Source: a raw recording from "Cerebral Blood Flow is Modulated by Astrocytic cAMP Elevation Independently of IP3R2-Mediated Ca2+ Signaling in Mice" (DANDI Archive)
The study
The authors ask whether a rise in astrocyte cAMP changes the diameter of brain blood vessels in mice, and whether this needs calcium release through the IP3 receptor type 2. Blue light drives a cAMP-making enzyme, bPAC, expressed in cortical astrocytes. IP3R2 knockouts, startle and whisker stimulation serve as comparisons.

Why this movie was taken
It is one of many recordings, from the control group compared with the bPAC mice. Male C57BL/6j mouse, 11 weeks, ketamine-xylazine anaesthesia; somatosensory cortex from above, one-photon macroscope. A red astrocyte calcium indicator brightens as calcium rises; vessels are dark and single cells are not resolved. Left: fluorescence. Right: smoothed change from the first 14 s (mid-grey none, white brighter, black dimmer; black to white is -20% to +20%). A 25 ms blue pulse is expected at about 14 s, but its time is not stored or clearly visible in this file. The clip is an excerpt, 0 to 89.4 s, 150 frames about 0.6 s apart, each averaging 3 raw frames. Motion and bleaching are uncorrected; blood volume, movement and bleaching also change brightness. Spatial scale not recorded; the view may be rotated or mirrored.

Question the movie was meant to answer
In a control mouse, does the astrocyte calcium signal or the appearance of the vessels change around the time of the blue-light pulse, and if so where and when?

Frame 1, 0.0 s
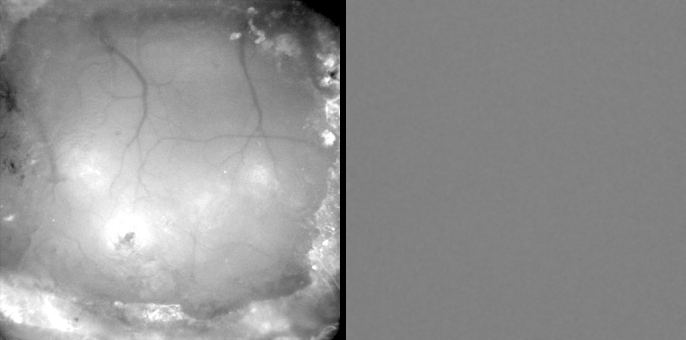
Astrocytes across this patch of somatosensory cortex carry a red calcium indicator, so their pooled signal forms the glowing tissue, while pial vessels branch over it as dark lines because haemoglobin absorbs light. Brightness is uneven, with several intense patches that probably mark dense indicator expression, perhaps around virus injection sites, rather than higher calcium.

Astrocytes wrap vessels with their endfeet. In other work, noradrenaline and other transmitters act on Gq-coupled receptors to release calcium from their endoplasmic reticulum through IP3R2, and vessel tone is set by contractile mural cells that respond to neurons, endothelium and possibly astrocytes. In bPAC mice, blue light makes astrocytes produce cAMP. This control mouse presumably lacks that enzyme, so the pulse expected near 14 s tests what light alone does, through heating, photoactivation of the indicator or direct effects on vessels.

The cortex is now at rest under ketamine-xylazine, which in other studies strongly dampens astrocyte calcium activity, partly because xylazine curbs noradrenaline release. The change map is almost uniformly mid-grey, in the close-up too, so neither the astrocyte signal nor the vessels depart noticeably from their average over the first 14 s. Slow spontaneous fluctuations can be judged only from later frames.

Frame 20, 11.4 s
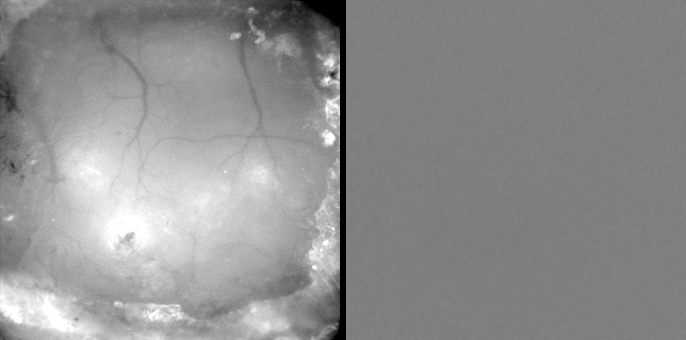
The astrocyte network stays quiet through the rest of this pre-pulse period. No region brightens, no calcium wave crosses the cortex, and the pial vessels keep the same course and apparent width. The change map stays close to mid-grey, varying by no more than the flicker between neighbouring frames. Because its reference is the mean of these same 14 s, a very slow drift would be partly hidden, but a transient of several percent would still stand out.

This fits the sedated state already described: with little noradrenergic drive, astrocytes probably do not release calcium together. Pooling light from many cells would also average away unsynchronised calcium events in single processes or endfeet, so the quiet applies to the population and not to each cell. Likewise, steady vessels at this resolution do not exclude small vasomotion. The baseline is therefore stable enough that a sizeable change after the expected pulse should be recognisable.

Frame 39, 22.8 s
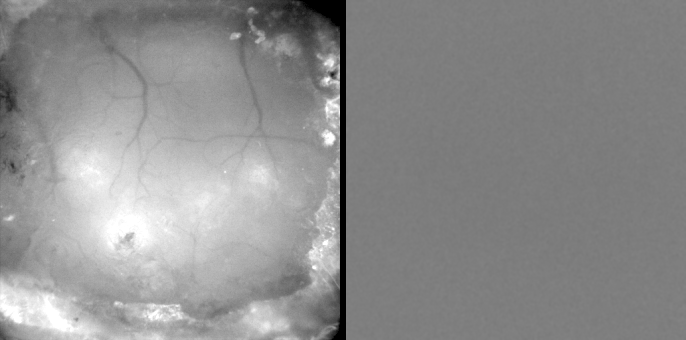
Neither the astrocytes nor the vessels respond visibly in the roughly nine seconds after the expected pulse. The pooled calcium signal stays near its baseline across the cortex, with no brightening, wave or local focus, and the pial vessels keep their apparent width and course. The change map at most drifts very slightly dimmer, by about half a percent and without a step or a vessel pattern that stands out; bleaching could explain that as well as a small change in calcium or blood volume.

In other work, IP3R2-dependent astrocyte calcium typically rises within seconds of Gq-receptor activation, so this window should catch a prompt, synchronised release if light alone triggered one. It also tests the vessels directly: in naive mice, enough blue light relaxes arteriolar smooth muscle and dilates arterioles with hardly any heating and no rise in astrocyte calcium (PMC5290324). No such dilation is visible here, perhaps because the pulse energy was below that threshold. Because its delivery and energy cannot be confirmed here, and slower responses remain possible, this is only provisional evidence against a light artefact.

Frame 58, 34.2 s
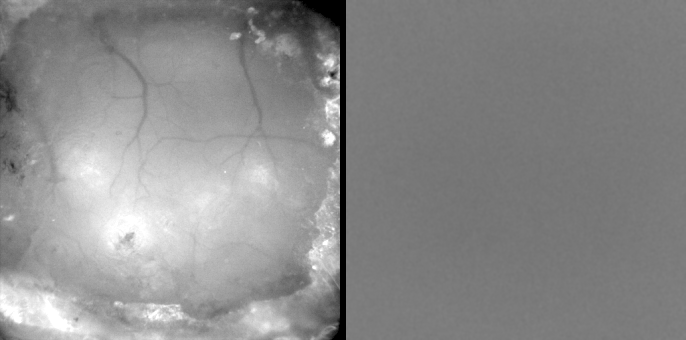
The astrocyte population still shows no calcium release about 20 s after the expected pulse, and the pial vessels hold their width and course. What continues is the faint, gradual dimming noted earlier, now roughly one percent below baseline and perhaps slightly stronger over central cortex than near the window edge. It builds without a step, a moving front or a focus.

Bleaching of the indicator is probably the simplest cause, since excitation light usually falls most strongly at the centre of the field. A small fall in resting astrocyte calcium, or a slight rise in capillary blood volume absorbing more light, could look the same. Dilation of the pial vessels is less likely, because widening walls should leave dark edges along their branches in the change map, and none appear. The longer quiet extends the provisional case against a light artefact to somewhat slower responses.

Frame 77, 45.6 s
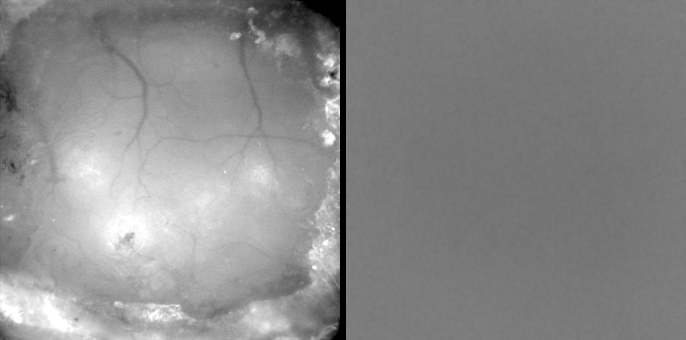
The astrocytes and pial vessels show no response to about 32 s after the expected pulse: no region brightens, no calcium wave crosses the cortex, and no dark vessel outline appears in the change map. The broad dimming continues at its slow, nearly steady pace, from about 1.2 to 1.6 percent below baseline over central cortex, roughly twice as strong there as at the edges.

Its time course helps a little with the cause. In other work, a brief blood-volume response to a stimulus usually peaks within several seconds and then recovers. This dimming crept in and has not reversed, which makes a light-evoked vascular transient less likely and favours bleaching, though a slow fall in resting calcium or a sustained rise in capillary blood remains possible. In neurons, the cAMP-driven current after a 50 ms flash on bPAC peaks within about a second and halves in about 10 s (PMC8522238). If astrocytes clear cAMP at a similar pace, this control now covers much of the period when direct cAMP effects would be expected in bPAC mice.

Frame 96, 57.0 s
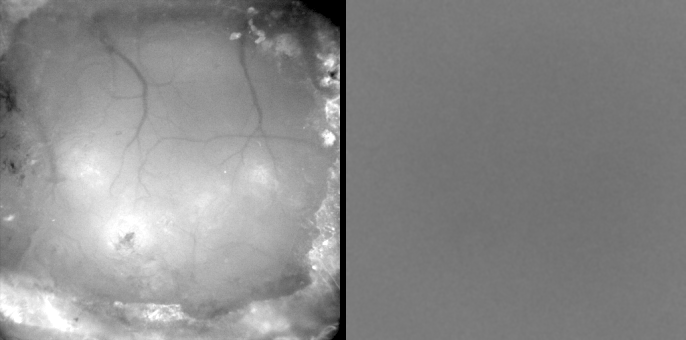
The astrocyte network and the pial vessels show no new response up to about 43 s after the expected pulse. No calcium rise, wave or focus appears, and the vessels keep their branching and their apparent width to within a few percent. The faint dimming over central cortex reaches around two percent below baseline, continuing slowly.

The larger pial vessels do not catch the eye in the change map, but averaged along their length they have dimmed slightly less than the tissue beside them, by about 0.2 percentage points, a difference that grew gradually with no step at the expected pulse. Dilation would darken them relative to the tissue, so this is the opposite sign. Bleaching would probably do this, because light over a vessel contains a smaller share from bleachable indicator in astrocytes and more constant background; a very slight fall in vessel blood content is another possibility. A fall in resting calcium, or a diffuse rise in capillary blood, could still contribute to the dimming. With no delayed transient so far, a slow light artefact also becomes less likely, provided the pulse was delivered.

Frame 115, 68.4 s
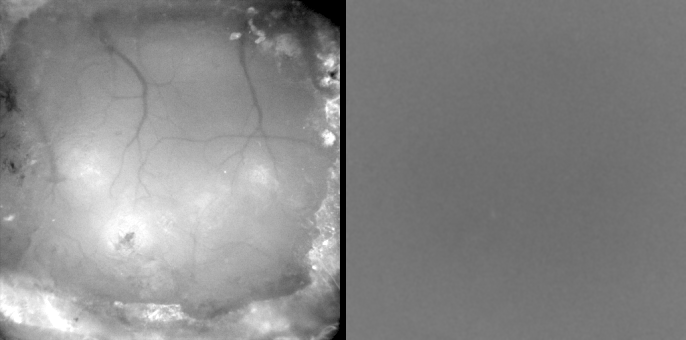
The astrocyte population still shows no synchronised calcium release about 54 s after the expected pulse, and the larger pial vessels keep their course and apparent width. The diffuse dimming continues, now about two and a half percent below baseline over central cortex and weaker toward the edges. Its slow, smooth course still favours bleaching over a vascular transient.

One very small structure does change. At the rim of the most intense indicator patch, a short, thin dark line, probably a small vessel, had kept its faint contrast until about 57 s. It then fades over roughly ten seconds and is almost gone by 68.4 s, which appears in the change map as a slightly elongated spot about one percent brighter than its surroundings. The match in place and shape suggests that red cells left this segment, through narrowing or a local rerouting or interruption of flow, so that it absorbs less light. A calcium rise in the endfeet along it could also brighten it, and a slight focus change is not excluded, but the whole-field drift is far too small and gradual to produce it. It stays confined to one site and begins more than 40 s after the expected pulse, so a spontaneous local event is likelier than a response to light.

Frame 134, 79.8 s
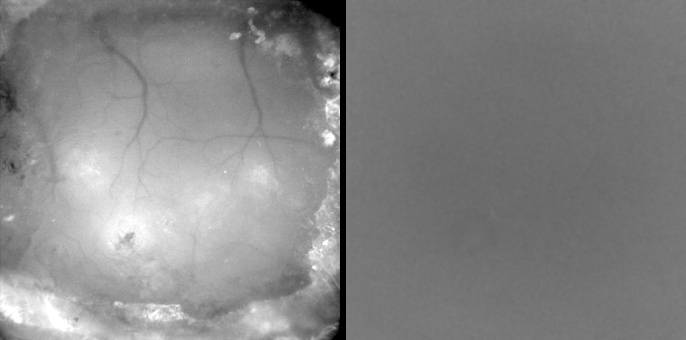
The astrocyte population and the larger pial vessels remain without a visible response to about 66 s after the expected pulse. No calcium wave or synchronised rise crosses the cortex, and the vessels keep their course and apparent width. The diffuse dimming deepens slowly to about three percent below baseline over central cortex, with bleaching still its likeliest cause.

The small bright spot at the rim of the most intense indicator patch now persists, holding at about 0.8 to 1 percent above its surroundings without spreading, and the thin dark line beneath it stays almost invisible. A change that lasts more than ten seconds as a plateau fits a small vessel segment that has lost red cells and not refilled better than repeated brief calcium rises in endfeet. A sustained local calcium rise, or a slight change of focus, cannot be excluded at this resolution. The late onset argues against a direct effect of the pulse.

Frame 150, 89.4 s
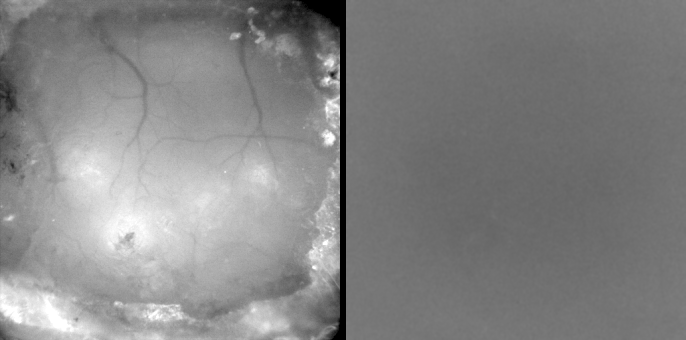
The recording ends with the astrocyte population and the larger pial vessels still showing no visible response, about 75 s after the expected pulse. No calcium rise or wave crosses the cortex, and the vessels keep their course and apparent width. The diffuse dimming is now a little over three percent below baseline over central cortex, so bleaching remains its likeliest cause, though a slow fall in resting calcium or a diffuse rise in blood volume is not excluded.

The small bright spot at the rim of the most intense indicator patch stays in place to the end, weakening only slightly, so the probable small vessel beneath it has regained little of its dark contrast. Lost red cells remain the simplest reading, with a local astrocyte calcium rise as an alternative.

If the pulse was delivered, light alone evoked no large, synchronised astrocyte calcium release or obvious pial dilation in this sedated control. Such changes in bPAC mice could then be more confidently attributed to cAMP. Small diameter changes and calcium events in single endfeet would escape detection here, and one control recording cannot settle the question.

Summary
Cortical astrocytes surround neurons and wrap vessels with endfeet. In other work, neuromodulators release astrocyte calcium through IP3R2, while mural cells set vessel diameter. Here the pooled astrocyte calcium signal fills the cortex, and pial vessels show as dark branches because blood absorbs light.

From 0 to about 14 s, the sedated astrocytes were quiet and the vessels steady. After the expected pulse, no calcium rise or wave crossed the cortex, and the larger pial vessels kept their course and, to within a few percent, their apparent width to 89.4 s. A diffuse dimming crept in at a nearly steady pace, about half a percent at 22.8 s, one to two percent by 45.6 s and a little over three percent over central cortex at the end. Bleaching is its likeliest cause, although falling resting calcium or rising capillary blood volume could contribute; other anaesthetised controls of this study dim by about the same amount. From about 57 s, a short, thin dark line at the rim of the most intense indicator patch, probably a small vessel, lost its contrast over roughly ten seconds and hardly regained it. Ketamine-xylazine probably helped keep the astrocytes quiet by reducing noradrenergic drive.

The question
Partly answered. Around the expected pulse, I see no prompt change in astrocyte calcium or pial vessels anywhere: 11.4 s and 22.8 s look nearly alike, and 34.2 to 57.0 s add only the slow, diffuse dimming. By contrast, a bPAC mouse recorded in the same way brightens by more than 25 percent, peaking about 9 s after the expected pulse. Along the pial vessels the signal fell slightly less than in neighbouring tissue, by about 0.35 percentage points late in the movie and without a step, which is opposite to what dilation would give. The small-vessel change begins more than 40 s after the expected pulse and is unlikely to be a direct response.

The pulse's delivery and energy cannot be confirmed, so the movie cannot prove that light has no effect; in naive mice, enough blue light does dilate arterioles (PMC5290324). Calcium events in single endfeet, small diameter changes and slow changes hidden under the dimming would be missed.

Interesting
1. The dimming is strongest where the indicator is brightest over central cortex, about half as strong at the edges, and slightly weaker over pial vessels. Bleaching of the indicator above a more constant background is probable (moderate confidence), but falling resting calcium or more capillary blood could look similar. Recording without a blue pulse, at several excitation strengths, alongside a calcium-insensitive red protein and haemoglobin reflectance, would separate these.

2. A probable small vessel beside the most intense patch fades between about 57 and 69 s, leaving a lasting spot about one percent brighter than its surroundings. Loss of red cells, through narrowing or an interruption of flow, is the simplest reading (low to moderate confidence); a sustained calcium rise in nearby endfeet or a slight focus change could mimic it, while the tiny, gradual tissue drift cannot. Two-photon imaging of endfeet with a labelled plasma dye would separate blood from calcium.

3. The most intense indicator patch contains an irregular dark core throughout, which dims less than the bright ring around it, as tissue with little indicator would. This could be an injection site with residual blood or tissue damage, ringed by strongly expressing or reactive astrocytes (low to moderate confidence). If so, astrocytes there may not represent healthy cortex. Histology for GFAP, iron deposits and indicator, compared with injection records, would test this.

